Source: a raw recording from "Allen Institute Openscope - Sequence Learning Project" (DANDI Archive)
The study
Head-fixed mice on a running wheel passively watch three 2 s greyscale natural movie clips (A, B, C) while multi-plane two-photon imaging records four visual cortical areas at two depths each. Random-order sessions come before and after training sessions, in which A-B-C is repeated for 50 min, followed by 20 min of random order. The study asks whether cortical neurons come to predict a learned sequence, and whether this is common to several areas.

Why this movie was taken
It is one of many recordings, not chosen for its content. It covers repeats 2-12 of 500 at the start of a training session, with no earlier training on record. Awake female mouse 688426 (145 days, Cux2-CreERT2;Camk2a-tTA;Ai93) expresses GCaMP6f in upper-layer excitatory neurons; it brightens when a cell fires. Primary visual cortex, 269 µm deep, single plane. Left: fluorescence. Right: dF/F against each pixel's median in the clip, 0 to +86%; flickering speckle is noise. Clips run back to back: A at 0.8 s, B at 2.8 s, C at 4.8 s, then every 6 s or so. Running averages 16-36 cm/s per 3 s bin. There are 142 frames about 0.42 s apart, each averaging 4 raw frames, so fast events are blurred; motion-corrected, smoothed and shrunk. The caption's 1.18 µm pixel size may or may not include shrinking.

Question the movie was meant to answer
Which cells change brightness, when, and is their activity related to particular clips or to their repeats?

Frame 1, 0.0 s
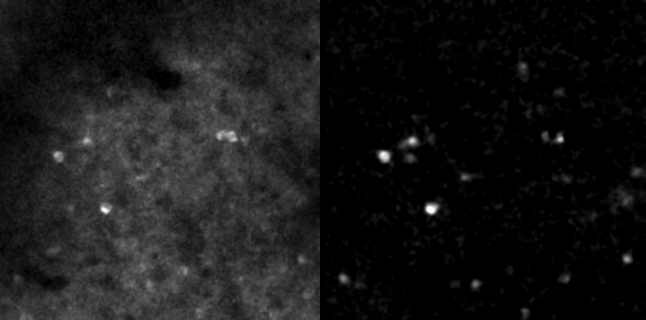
Excitatory neurons of the upper layers of mouse primary visual cortex are being watched as they process natural movies. At 269 µm these Cux2-lineage cells probably lie in deep layer 2/3 or near layer 4, where they combine thalamic and local input with feedback and running-related signals. When a cell fires, calcium enters through voltage-gated channels and GCaMP6f brightens, then fades over several hundred milliseconds, so each bright soma reports recent spiking. The diffuse haze is neuropil, the mesh of labelled dendrites and axons; dark patches are probably blood vessels crossing the plane. The experiment asks whether repeating A-B-C changes these responses, as it might if the circuit learned to predict the next clip.

At this moment the last second of clip C is playing, just before A begins the third repeat. Activity is sparse, as is typical of upper-layer visual cortex: two well-separated somata stand far above their own medians, reaching the top of the dF/F scale, while about ten others are modestly raised and most of the tissue is quiet. In the close-pair of bright cells, high raw fluorescence goes with only a moderate dF/F, so part of their brightness is their usual level. One frame cannot tell a response to C from running-related or spontaneous firing; recurrence at later C clips would.

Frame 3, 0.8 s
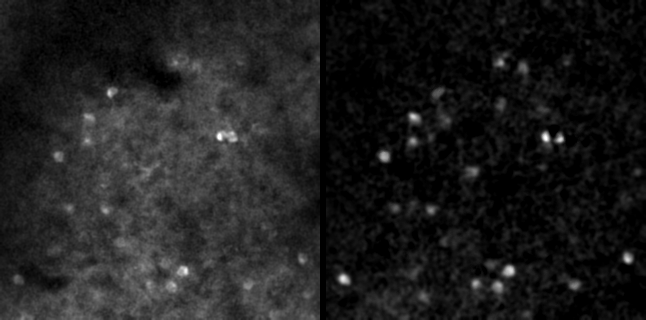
The active set of neurons turns over at the end of C and the switch to A, as spiking passes from one sparse group to another. The isolated soma that topped the scale fades stepwise over 0.8 s to a weak signal, which fits GCaMP6f clearing after a burst that has ended. The cell to its upper left drops by 0.4 s but then holds, so it probably kept firing at a lower rate.

One member of the close pair brightens strongly by 0.4 s and stays up, so it was recruited while C was still playing and cannot be answering A. Between 0.4 and 0.8 s a second group rises: a cluster of about three somata low in the field, a cell near the lower vessel, and several higher up. Their timing suits an onset response to A only if this averaged frame extends past the switch; late C content or running could equally drive them. The next A onset, near 6.8 s, will test this.

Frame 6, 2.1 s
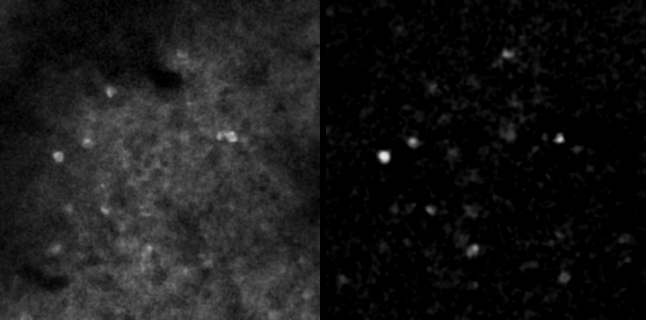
Spiking passes through a sequence of small cell groups as A plays, with only a few neurons firing throughout. The group that was up at 0.8 s decays quickly: the low three-cell cluster is much dimmer by 1.3 s and almost gone by 1.7 s, with the cell by the lower vessel fading more slowly. This suits a brief burst followed by calcium clearance. Such an early decline leaves little time for an A-onset response, so late C or running remains plausible.

The soma at the left edge of the active region does the opposite, rising by 1.3 s and staying strong through 2.1 s. GCaMP6f would have faded, so the cell probably kept firing. In the close pair, the left member fades while the right stays raised, so the neighbours are not simply sharing one signal.

Others join briefly: a cell beside the pair at 1.3-1.7 s, one low on the right at 1.7 s, and one in the lower centre at 2.1 s. They may follow successive scenes in A, but only recurrence near 7-8 s would support that.

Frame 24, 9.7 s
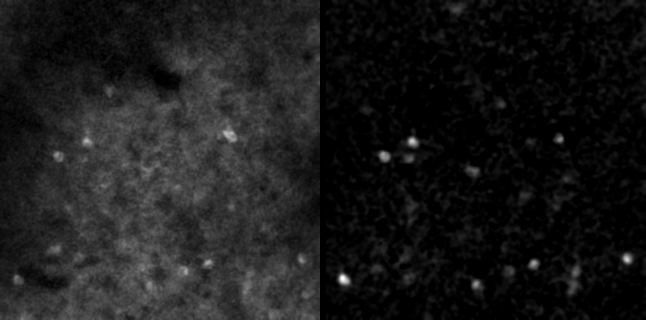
The network now shows its first hints of clip-linked recurrence, alongside a larger set of neurons that fire across clips. A faint soma beside the upper vessel is raised at 2.1 s, near baseline through B and C, and back at 8.0-8.4 s, again in the latter half of A. A low-right soma is raised early in B at 2.9-3.4 s, silent by 4.6 s, then up again from 8.4 s and peaks at 9.3 s in the next B. At the C-to-A switch, a central soma and several low ones that rose at 0.8 s are up again at 6.7-7.2 s, though not every member of that group returns. These may follow particular scenes, but two passes are weak evidence, and prediction cannot be inferred.

Other neurons do not repeat: a lower-left soma strong in the first B is quiet in this one, and the lower-centre cell from 2.1 s does not return at 8.4 s. Meanwhile the left-edge cell, its neighbour and, from 3.4 s, the bottom-left soma stay raised through A, B and C, suggesting renewed spiking, perhaps driven by running or arousal. The late-B burst furthest right of the close pair at 4.6 s has cleared by 5.9 s.

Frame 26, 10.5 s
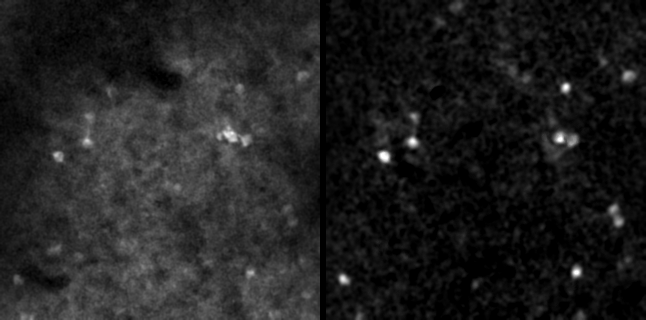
Late in the second B, the network moves from one sparse group to another, and several neurons fire at nearly the same point as in the first B. The soma above the close pair, modestly raised 1.4-1.8 s into the first B, is strong at 10.5 s, about 1.7 s into this one. The lower of two touching somata further down on the right was also up at 4.6 s, and the low-right soma that rises here by 10.1 s was up at 4.2 s, though it fired in C as well. Signals fell to low levels between passes, so this is renewed spiking and not leftover calcium. Two matching passes favour a response to late-B content, but chance or running remains possible, and clip C has not yet begun.

The match is incomplete. The soma that burst at 4.6 s, one cell beyond the close pair's nearest right-hand neighbour, stays dark now. That nearest neighbour rises moderately in both passes.

The bright right member of the pair also climbs. Meanwhile the low-right cells active at 9.7 s fade, as expected if their firing has stopped. The left-edge cell strengthens and its neighbour stays up, so these probably keep firing regardless of the scene.

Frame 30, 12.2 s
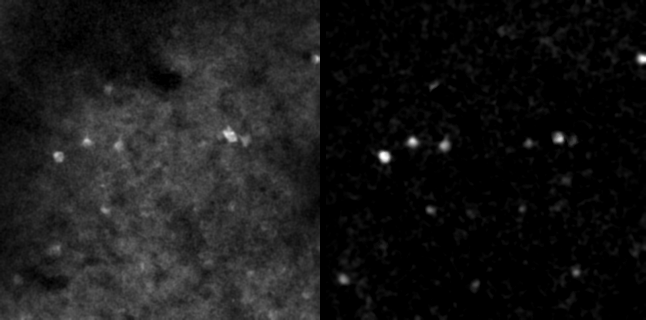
The population moves into clip C by handing spiking to a few new neurons while the late-B group falls silent. The soma above the close pair loses most of its signal by 10.9 s. The two touching somata further down hold until then and are nearly gone by 11.8 s, consistent with ended bursts and calcium clearance. The cell just right of the pair stays up until 11.4 s before fading, so it probably kept firing into early C; its response may not be confined to late B.

A soma near the top flares at 10.9 s and decays. It was also up at 4.6-5.0 s, so it has now fired at two B-to-C switches and may follow either late B or the onset of C. A right-edge soma comes up by 11.8 s and stays bright, as it did late in the previous C at 6.3-6.7 s. The lower-left soma that topped the scale at 0.0 s rises weakly here, as it did at 5.9 s, always 1.0-1.4 s into C. The cell left of the pair and one beside the left-hand persistent cells, up by 12.2 s, are newer C candidates.

The left-edge cell dips at 11.4 s and recovers, indicating renewed spikes. The diffuse dF/F also falls after 11.4 s, perhaps from weaker neuropil activity or a slight focal shift.

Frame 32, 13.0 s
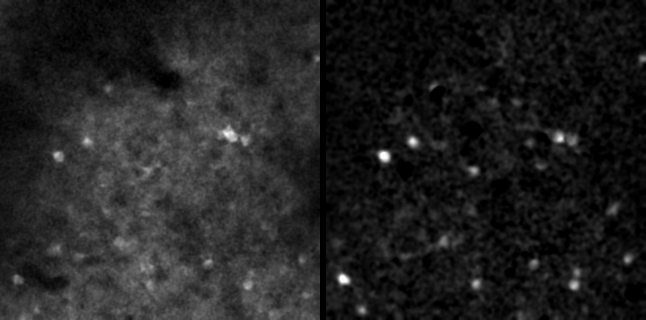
As C ends and A begins near 12.8 s, spiking passes to neurons low in the field, while some C candidates fall silent. The soma beside the left-hand persistent cells weakens by 12.6 s and is nearly gone by 13.0 s. The right-edge soma holds until 12.6 s, then drops sharply, so both probably stopped firing as calcium cleared. Several low somata are up by 12.6 s, before A, so that rise cannot be an A response. One on the low right also fired at the previous switch, at 6.7 s, so late-C content is a plausible drive.

The soma just right of the close pair brightens again in late C, so its firing is not confined to B. The bottom-left soma climbs through both frames, consistent with renewed spiking.

At 13.0 s a central soma and one lower down, with a process-like streak, appear. The central soma also rose at 0.8 s and 6.7-7.2 s, so this is its third pass at the C-to-A switch, which favours spiking. Dark gaps and diffuse dF/F appear as well, so a slight focal shift may contribute, perhaps from running.

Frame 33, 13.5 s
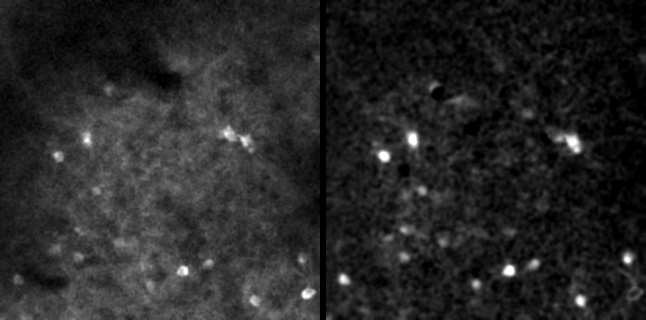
The imaging plane is probably moving in depth as A begins, so part of this turnover is not spiking. Between 13.0 and 13.5 s the fine background texture changes across the whole field. In the same step a bottom-right soma, dim since the start, doubles its raw fluorescence, yet its dF/F is only a thin outline with a process leading away. Its interior has only reached its clip-wide median, so it is more likely a cell coming into focus than one bursting. The process-like streak lower down vanishes, as the shift could explain; the central soma fades too, but its earlier returns at this switch fit the end of a burst.

Against that background, about 0.7 s into A, a lower-centre soma and one on the low right jump from baseline to the top of the scale, and the cell just right of the close pair climbs despite the end of C. These may be real bursts, but refocusing could contribute. The left-edge cell stays strong through both frames, consistent with continued firing, and its neighbour brightens. Diffuse dF/F is the highest so far, perhaps from neuropil activity.

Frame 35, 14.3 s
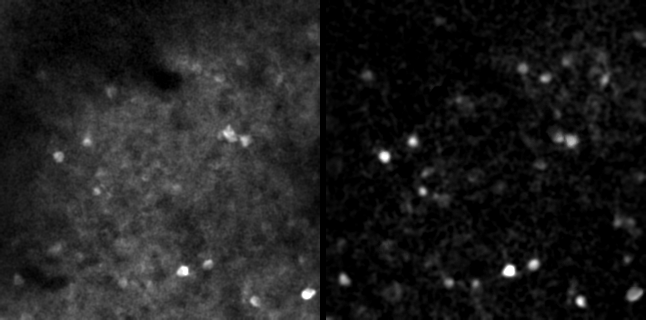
The shift in depth has settled and not reversed. The dark, soma-sized gaps and the process beside the bright bottom-right cell persist partly at 13.9 s and are largely gone by 14.3 s, while that cell fills from outline to solid. The fine background texture still differs from that before 13 s, however, so the cell's apparent recruitment is probably mostly refocusing.

The clearest spiking event is in a soma below the left-hand persistent cells: it surges by 13.9 s, about 1.1 s into A, and loses about a third of its signal by 14.3 s, as after a burst. The left-edge and lower-centre cells stay high, consistent with continued firing, while the left-edge cell's neighbour and the cell right of the close pair weaken. A right-edge low soma falls sharply, through silence or refocusing.

Several upper-right somata appear at 14.3 s, 1.5 s into A. One lies beside the upper vessel, but about two cell widths from the faint cell that rose late in both earlier A clips. It is a different neuron, so this is not a third pass, and refocusing may have helped to reveal it.

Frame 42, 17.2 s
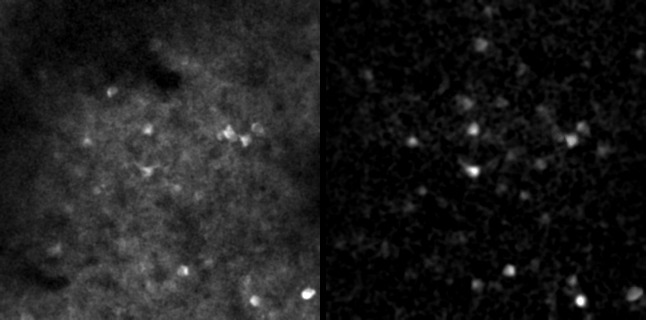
The third B coincides with strong firing in two cells right of the close pair. The nearer one is already strong in A, dips at 14.7 s, then climbs and stays high to 16.4 s, about 1.6 s into B, before weakening as C begins. It was moderately raised late in both earlier B passes, so a B drive is plausible, but it is clearly not exclusive. The soma to its upper right joins by 15.1 s and peaks with it, perhaps sharing that input. The cell touching that soma, which burst late in the first B, is only weakly raised.

A soma beside the upper vessel reaches the top of the scale by 14.7 s in both signals, so refocusing alone is unlikely. It rises in late A and fades through B, but it is not the faint vessel-side cell of the earlier A passes, so this is no recurrence yet. The lower-centre and low-right somata stay near the top through much of B, as sustained firing would.

The left-edge cell falls silent by 17.2 s, correcting my suggestion that it fires regardless of scene; arousal or running may have changed.

At 17.2 s the central soma seen near C-to-A switches is at its brightest, early in C, with process-like extensions. A different partner, above it, joins, so C responses and a depth shift both remain possible.

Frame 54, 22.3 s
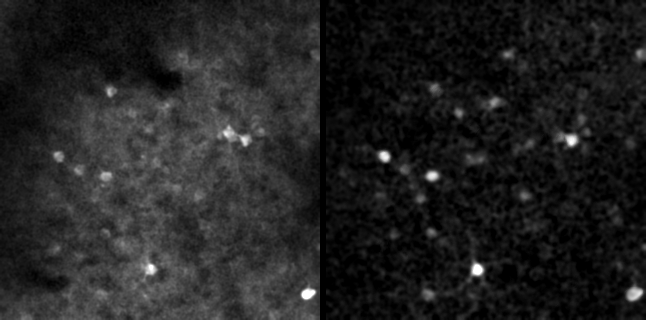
Recurrence is now clearest near the C-to-A switch. The lower-left soma that topped the scale at 0.0 s surges again at 18.1 s, 1.2 s into C, the phase at which it also rose weakly in the two C passes between. By 18.5 s the left pair member flares, as it did at 0.4 s, together with its right neighbour. GCaMP6f would have cleared between passes, so these are new spikes at a repeated moment of the sequence.

The cell just right of the close pair is strong in the fourth B at 21.5-22.3 s, but it was nearly as strong late in C and in A, so its drive is broad. Its upper-right companion fades.

Another lower-left soma rises before A, holds the top of the scale from 19.4 to 21.0 s, then fades in B; it lies well away from the cell that burst near 13.9 s. The lower-centre soma of the third A is dark at 19.8 s, weakening its link to early A, and a neighbour of it fires in B instead. The vessel soma of 14.7 s fires again, starting in late C and peaking at 18.9 s. An upper-right soma flares about 1.3 s into A.

The left-edge cell resumes firing by 19.4 s. Thin processes appear with the bottom-right cell at 18.1 and 21.5 s, perhaps calcium in its dendrites, though the displaced plane could expose them.

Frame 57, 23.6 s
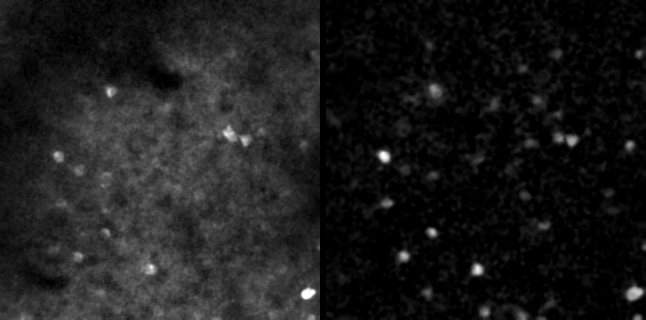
The switch from B to C, near 22.8 s, again passes spiking between small groups, with partial overlap. A soma to the lower right of the left-edge cell falls sharply by 22.7 s and is faint by 23.1 s, so its burst probably ended before C. The cell just right of the close pair fades more slowly through early C, while the right pair member peaks at 23.1 s.

Two lower somata rise before the switch and cannot be answering C alone: one peaks at 22.7 s, the other at 23.1 s, then both weaken. By 23.1 s, about 0.3 s into C, somata appear near the right edge, above the close pair and below the left-edge cell. The right-edge one lies far below the C candidate from 11.8 s, so it is a new cell and not a second pass. A lower-left soma is rising strongly by 23.6 s.

The left-edge cell stays bright across the switch, consistent with continued spiking. The lower-centre soma weakens a little and its attached process disappears, as expected if calcium is clearing from both, though focus could contribute.

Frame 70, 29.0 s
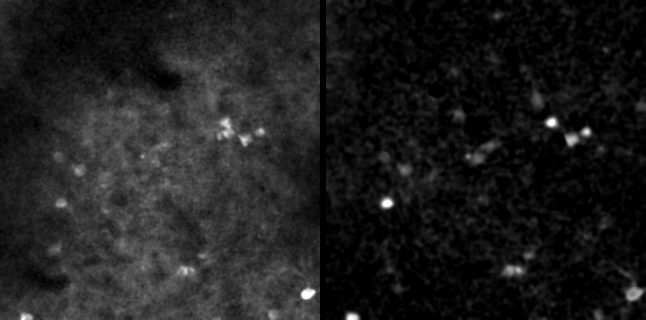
Through A and B, spiking is handed to a few neurons, some recurring and others shifting their timing. The upper-vessel soma tops the scale by 25.2 s, about 0.4 s into A, close to its phase in the previous pass, and is gone by 28.2 s. The upper-right soma that flared late in the fourth A fires again at 26.1-26.5 s, at nearly the same point.

The cell just right of the close pair rises again by 27.3 s, about 0.5 s into B, after some firing in A, so its drive is broad. The soma beyond it that burst late in the first B returns at 28.2-29.0 s, strong about 1.7 s into the clip; it was dark or weak in the three B passes between. Its touching neighbour, active in the third and fourth B, stays silent.

A soma below the left-edge cell surges from 24.8 s and, with dips and recoveries, stays active through B, which suggests renewed spiking and no strict clip link. The left-edge cell meanwhile falls nearly silent by 28.2 s.

A soma at the lower-left border bursts by 28.2 s. At 29.0 s, while the mouse runs at its slowest, the bottom-right cell doubles its raw brightness with an outline-like dF/F and a process, the background texture steps, and a dark soma-sized gap opens near the upper vessel. Another depth slip probably complicates this B-to-C switch.

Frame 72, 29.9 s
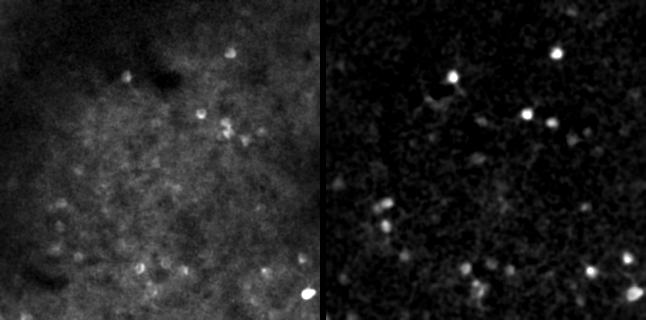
About 0.6-1.1 s into the fifth C, spiking passes from the late-B group to a new set of neurons. The two cells right of the close pair fade through both frames, and the soma at the lower-left border drops sharply by 29.4 s, consistent with ended bursts and calcium clearance.

Somata left of the upper vessel and near the top rise by 29.4 s and reach the top of the scale by 29.9 s. One up and left of the close pair joins them, surging mainly in the second step, as do two low-right somata. These rises begin after the switch, making visual drive by C plausible. None of the three upper cells fired this strongly in an earlier C, so a reliable C response is not shown.

The close pair itself is near its median. A soma just above it, already at the top of the scale at 29.0 s, weakens only modestly, so its activity spans the switch. The plane remains displaced: the bottom-right cell fills in while its process fades, and a dark gap near the upper vessel enlarges. Refocusing could therefore contribute, especially to the soma beside that gap.

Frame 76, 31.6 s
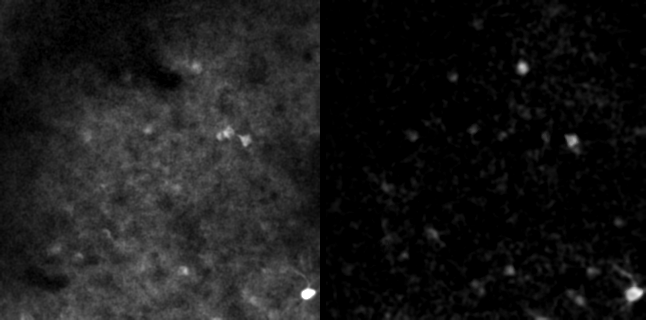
The C-active group falls silent as A begins near 30.8 s, and the soma beside the upper vessel takes over. It is weak at 30.7 s, tops the scale by 31.1 s, about 0.3 s into the clip, then weakens. Its two preceding peaks, at 18.9 and 25.2 s, also fell within about 0.4 s of A onset, while its first strong burst ran from late A into B. Three similar passes make a link to the start of A plausible. Because C always precedes A, visual drive and anticipation cannot be told apart here.

The C responders end at different times. The topmost soma and the one up and left of the pair fade from 30.3 s, while the one left of the vessel holds until 30.7 s and then dims over 0.8 s, fitting calcium clearance. A lower-left soma bursts from 30.3 to 30.7 s, in late C, as it did at 23.6-24.4 s in the previous C.

The cell just right of the close pair strengthens at 31.6 s, again outside B. Diffuse dF/F falls, and the bottom-right cell's process reappears, so either weaker neuropil activity or another depth change could contribute.

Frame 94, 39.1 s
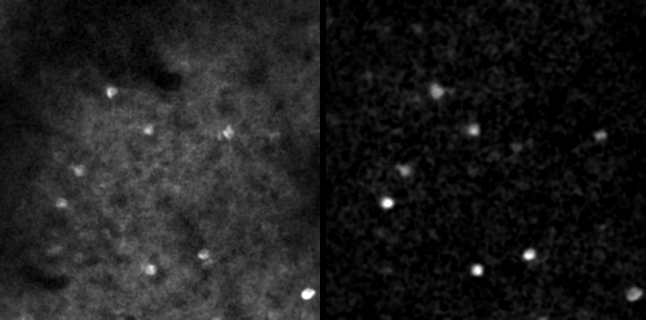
Some clip links lapse while others hold, as the network goes from near silence in the sixth B to a new active set in C. At 34.1 s, 1.3 s into B, both cells right of the close pair are at baseline, although the nearer one had fired in all five earlier passes. Its drive is variable, perhaps gated by running or arousal, or adapting. The soma beside the upper vessel fades by 34.1 s and stays silent in the next A.

The left member of the pair rises by 34.5 s, before C, peaks at 34.9 s, dips, and bursts again to 36.6 s, 1.7 s into C. Only the second burst falls at the late-C phase at which it also fired at 0.4, 18.5 and 24.4 s. The lower-left soma of the two previous late C passes fires at 35.3-36.6 s, its third in a row, now earlier in the clip. The upper-right late-A soma flares at 32.4 and 38.3 s, as at 20.2 and 26.5 s.

A lower-centre soma persists through A into B, and another to its right joins by 37.9 s, so their firing crosses clips. By 39.1 s, early in B, the left-margin soma that was active at 25-29 s also surges.

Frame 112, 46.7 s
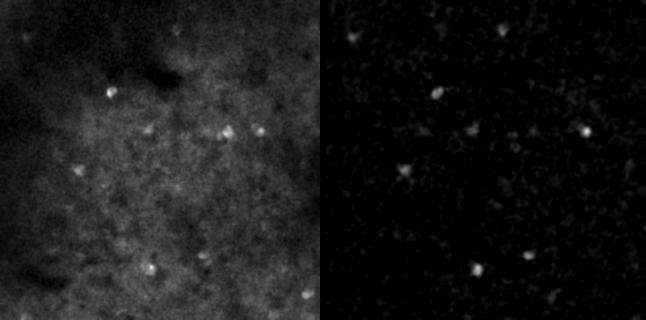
Spiking passes through the seventh B, C and A, with clip links that hold in some neurons and lapse in others. The left-margin soma is nearly dark by 40.4 s, so its burst probably ended soon after B began. The lower-centre soma also falls silent while the one to its right reaches the top of the scale, so the two do not simply share one drive. That cell fades by 42.9 s, fires again in late A at 43.8-44.2 s, then weakens in B.

The left pair member is quiet at 41.7 s, about 0.8 s into C, but fires at 42.5 s, 1.6 s in, the late-C phase of 0.4, 18.5, 24.4 and 36.6 s. It fires again in late A at 44.2 s, as it did at 20.6 and 32.0 s, so it probably answers two moments of the sequence. The upper-right late-A soma also flares at 44.2 s.

In the eighth B, two touching somata right of the pair rise by 45.4 s, and the lower right one dominates by 46.7 s. This is the cell that burst in the first and fifth B, returning after lapses in the sixth and seventh.

A soma below centre with process-like extensions appears only at 44.2 s. A burst could explain it, but the bottom-right cell is dimming then, so a depth change may contribute.

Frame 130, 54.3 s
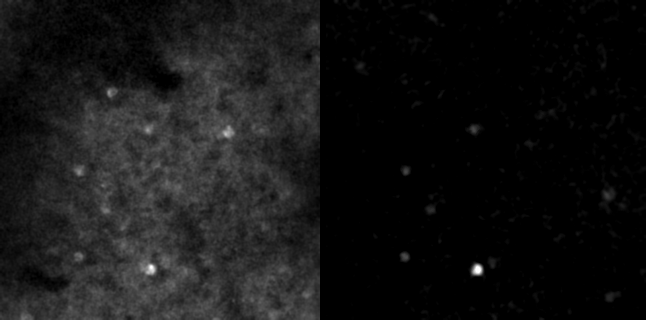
Two drives separate here: one small group fires during B, while a lower-centre soma rises late in B and carries through C. That soma is moderate as the eighth C begins, having risen at 46.3 s, tops the scale about 1 s in and 0.4 s into the next A, then dims and is silent at 51.3-51.7 s. It returns by 52.2 s and is at the top by 52.6 s, still before C, then stays high to 54.3 s. GCaMP6f would have cleared between, so the return means new spikes. Both rises come 1.3-1.4 s into B, so C onset cannot drive them; late-B content is plausible, though this cell fired through A and B earlier.

The left pair member fires at 48.4 s, again late in C.

Right of the close pair, two touching somata separate in time: only the lower right one is bright at 46.7 s and only its upper left partner at 50.5 s in late A. The partner peaks at 51.3 s, early in B, and both are bright 0.9 s in. Both are nearly quiet by 53.0 s. They therefore share only part of their drive, and the lower right one repeats in B more consistently. A lower-left soma appears at 54.3 s, perhaps the earlier late-C one, although it was quiet at 48.0 s.

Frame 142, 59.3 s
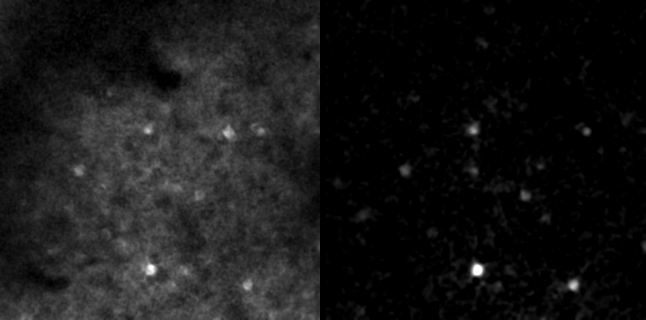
A lower-centre neuron again rises late in B, and another cell keeps returning in B. The lower-centre soma stays at the top of the scale through A, dims 0.8 s into the tenth B, then fires strongly again by 58.5 s, just before C. This is its third consecutive rise at this phase, after 46.3 and 52.2 s, so late-B content is the simplest drive. Anticipation of C is conceivable, but its firing through A shows that the link is loose. Its right-hand neighbour is active from 55.1 s, dims with it in B, then falls silent, so they share only part of their drive.

The left pair member peaks near the A-to-B switch and fades by 57.6 s, another late-A burst after those at 20.6, 32.0 and 44.2 s. The lower right of the two touching cells right of the pair then rises in B, peaks about 1.2 s in and fades as C begins, its third strong B in a row.

At 59.3 s, central and low-right somata appear, but the upper-left soma nearly vanishes and the gap by the upper vessel enlarges, so a depth slip may contribute.

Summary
Upper-layer excitatory neurons of V1 answered the repeating movies sparsely and with partly repeatable timing. Small groups spiked briefly, calcium brightened GCaMP6f, and the signal faded over about a second as firing passed to other cells. Some cells fired across clips: the left-edge cell until about 16 s and again from 19.4 to 28 s, the cell just right of the close pair from 10.5 to about 32 s, and a lower-centre soma for much of 46-59 s. Others kept to one moment of the sequence but skipped passes. Other work describes mouse V1 movie responses in the same way, as sparse, well-timed but stochastic episodes [PMC8397750]. Visual, local and running-related input probably combine to select these cells. The mouse ran throughout, and its 3 s running averages did not follow the diffuse fluorescence. The imaging plane probably shifted at 13.0-13.9 s without promptly returning, drifted partly back by 28.6 s and shifted again at 29.0 s, which accounts for some apparent recruitment.

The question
The movie answers it better than single frames suggest. About 40% of some 146 active sites (59) fired with repeatable timing across the 6 s cycle, against 1-4 sites for wrong cycle lengths. Activity patterns correlated 0.10-0.13 when the same moment of the same clip returned, and about zero or below otherwise. An upper-right soma fired 1.2-1.5 s into A in five passes running (20.2-44.2 s). The left pair member fired late in C at 0.4, 18.5, 24.4, 36.6, 42.5 and 48.4 s, and late in A at 20.6, 32.0, 44.2 and 56.8 s. The lower right of the touching cells right of the pair fired strongly in five of ten B clips (4.6, 28.6, 46.7, 52.2, 58.1 s). A vessel-side soma peaked near A onset at 18.9, 25.2 and 31.1 s. Few of these were exclusive or unfailing. The timing was present from the earliest repeats, which favours visual drive over learning. No learned prediction is shown, and fixed clip order prevents a test. Active sites per frame fell by about half from the first to the second half of the clip, but adaptation, depth drift and bleaching cannot be separated.

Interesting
1. A random-order recording from this mouse, four days earlier, also showed more similar patterns when the same clip moment returned, clearly for B (0.10) and weakly for A and C. Fixed order is therefore probably not needed for the timing. Confidence is moderate, from one minute and different cells. Following the same cells from random to fixed order would test it.

2. Touching somata right of the pair alternated (lower one at 46.7 s, upper at 50.5 s), and the nearest cell to the pair fired far more broadly, so neighbours receive partly different drive. Confidence is moderate to high. Comparing their tuning and trial-to-trial correlations after neuropil subtraction would test it.

3. The bottom-right cell was dim until 13.0 s, brilliant from 13.9 s, dimmer by 28.6 s, brilliant again from 29.0 s and dim by 48 s. Its brightness closely followed the change in background texture, so depth shift explains most of it, although firing may add. Confidence is moderate to high. Matching frames to a z-stack would show whether displacement accounts for it, and finer wheel data might show why it moved.

